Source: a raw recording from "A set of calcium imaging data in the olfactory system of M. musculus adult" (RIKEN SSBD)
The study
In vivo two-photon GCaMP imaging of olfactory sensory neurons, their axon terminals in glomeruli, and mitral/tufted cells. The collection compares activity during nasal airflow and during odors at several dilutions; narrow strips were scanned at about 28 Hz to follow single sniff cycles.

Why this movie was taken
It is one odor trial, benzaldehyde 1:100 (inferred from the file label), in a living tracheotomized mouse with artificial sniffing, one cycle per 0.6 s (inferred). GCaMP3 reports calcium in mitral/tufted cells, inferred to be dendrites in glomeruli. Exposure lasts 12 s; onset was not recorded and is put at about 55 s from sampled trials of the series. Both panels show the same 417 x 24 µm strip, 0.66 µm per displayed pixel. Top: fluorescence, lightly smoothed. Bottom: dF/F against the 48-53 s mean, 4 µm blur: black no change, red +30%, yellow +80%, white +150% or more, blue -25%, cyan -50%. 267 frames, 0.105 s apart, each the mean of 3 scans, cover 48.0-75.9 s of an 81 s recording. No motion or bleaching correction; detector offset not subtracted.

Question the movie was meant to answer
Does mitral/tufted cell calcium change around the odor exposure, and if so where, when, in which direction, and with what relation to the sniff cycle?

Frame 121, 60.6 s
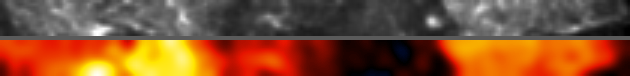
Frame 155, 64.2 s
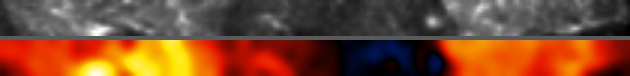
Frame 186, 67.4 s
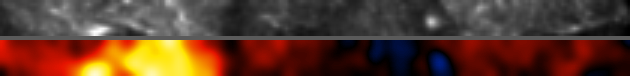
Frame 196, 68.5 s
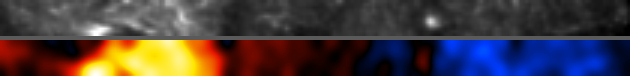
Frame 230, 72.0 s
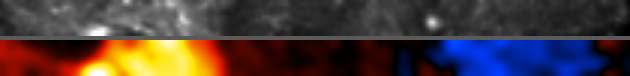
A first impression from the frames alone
The patch jumps above all its odor-period peaks as its neighbours fall silent. Seen: from about 50% at 67.0 s, the patch reaches about 83% at 67.4 s and about 105% at 67.7 and 68.2 s, and its border toward the strip center brightens and sharpens. The earlier notes report the same jump in the three repeat trials. Inference: release from lateral inhibition explains a rise at the moment input should end. Post-inhibitory rebound or a real off response of its sensory neurons are alternatives. Two peaks about one sniff apart after the neighbours stop suggest that some sniff drive remains in the patch, which matters for separating inhibition from delayed input.

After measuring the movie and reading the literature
Slow glomerular patch brightens when odor ends
In four of four repeats of one benzaldehyde field of view, a patch of output-neuron dendrites in the mouse olfactory bulb that lit up slowly and pulsed in opposition to its neighbours became brighter than at any time during the odor just as the neighbours went quiet, and then faded over about ten seconds; why it does so is untested.

Untested here, and needed for any claim of cause: sensory-terminal imaging of this glomerulus, silencing of its neighbours, and measured odor removal.

A glomerulus is a ball of neuropil where sensory axons meet mitral/tufted dendrites. Left and right regions of this strip answer benzaldehyde at once and pulse with each artificial sniff. A third patch, about 95-135 um along the strip, starts late: half-maximum at 56.9-57.7 s against 55.35-55.7 s.

The first reader said this patch jumps above all its odor peaks as its neighbours fall silent. In 4 of 4 trials it does: from an odor maximum of 89-96% to 100-111% afterwards, and none of 56 earlier sniff cycles exceeded the after-odor maximum. The margin over the best odor peak is modest; the step over the late-odor level is several times any same-lag change. All trials share one field and probably one mouse.

Could processing have made it? Averaging three scans still leaves nearly six samples per sniff. Background choice changes the size of dF/F, not the order, which both panels give. Blur or spill from the falling neighbours would lower the patch. The excerpt includes a baseline and 8 s after odor. The image shifts 1.0-1.6 um between baseline and odor but at most 0.43 um across odor end, and the jump survives registration. One depth is imaged, so a small focus change at odor end is not fully excluded, though the neighbours move the other way.

The reader's inference, release from lateral inhibition, is partly supported. During odor the patch pulses opposite to the right glomerulus (180-183 degrees, 4/4). After the last neighbour burst it omits its next dip, rising by 0.33-0.51 where earlier cycles fell by about 0.3. Its sniff swing falls by roughly 27-56% and its phase shifts by over 100 degrees, which weakens a simple continuation of delayed input.

Against it: bigger neighbour bursts did not bring bigger dips; cycle means were not consistently opposed; and fading neighbours did not let the patch climb. The patch decays over 9-12 s, so it has a persisting drive. Its slope is also steeper than usual in three trials, more than a missed dip. The strip centre also rises in 3 of 4 trials. Suppression could act on the patch's own sensory neurons. I put bulbar release near 45%, these neighbours as source at 15-20%, and sensory origin near 30%.

The record has no paper, and the probable source was not retrievable. Off excitation of mitral/tufted glomeruli with proposed release of inhibition is already reported (PMC13066794). What remains is one patch whose overshoot begins as one omitted dip.

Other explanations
1) Off response or relief of suppression in the patch's own sensory neurons (about 30%). For: inhibitory responses and antagonism exist in mouse sensory neurons (PMC7335155); slow onset and outlasting drive suggest unusual input. Against: nothing measured here; terminals not available.
2) Relief of overdrive (depolarization block) as odor washes out (about 8%). For: slow decay with residual sniff drive. Against: predicts a transient at odor onset, but the patch is only +0.14-0.20 in the first second, half-maximum 56.9-57.7 s against 55.35-55.7 s for the neighbours.
3) Intrinsic rebound of mitral/tufted cells (about 8%). Against: the patch is excited before odor ends and stays raised for many seconds.
4) Delayed or slow-clearing input alone, perhaps with a valve-linked airflow change at odor end (about 6%). For: antiphase could be latency; slow decay; stimulus and airflow were not recorded. Against: an extra increment is still needed to exceed every odor peak, and the left sniff pulse continues with nearly the same phase after odor.
5) Artefact (about 3%). See full report.

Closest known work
Nearest: PMC13066794 (passages opened). Post-odor activity in mouse mitral/tufted glomeruli (Thy1-GCaMP6f): ON and OFF patterns anticorrelated, lasting seconds, with suppression of active glomeruli and rebound of suppressed ones; the authors suggest release of odor-evoked inhibition. Same: cell type, dendrites in glomeruli, off excitation beside off suppression, proposed mechanism. Differs: awake mice, 5 s odor; passages read do not show an excited, antiphase glomerulus rising further by omitting a dip. It cites Patterson et al. 2013 PNAS (not opened) for odor afterimages. Left as new: only that description at sniff resolution, in one patch.
PMC6397952 (passages opened): mitral/tufted cells selective for concentration decrements; spikes, not glomerular images.
PMC6597857 (passages opened): artificial inhalation, inhalation-linked suppression of mitral/tufted cells; no off jump in passages read.
PMC7335155 (passages opened): antagonism and inhibitory responses in sensory neurons; relevant to rival 1.
PMC3578271 (abstract opening only, a check, not opened): juxtaglomerular neurons coding offset.

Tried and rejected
Movement: baseline-to-odor shift of 1.0-1.6 um along the strip is real and touches dF/F size, but odor-to-after shift is at most 0.43 um and the jump survives registration (odor 1.17-1.29, after 1.56-1.85). Display ceiling (0.04% of pixels) and repeated frames (none). Slow chance fluctuation. Three tests of neighbour-to-patch coupling within odor came out unsupportive and are reported against the reading. Exclusivity to the patch: rejected, since the strip centre also rises in 3 of 4 trials. My first phrasing that swing "halves" was too strong. Sensory-terminal and other-odor movies were not available.

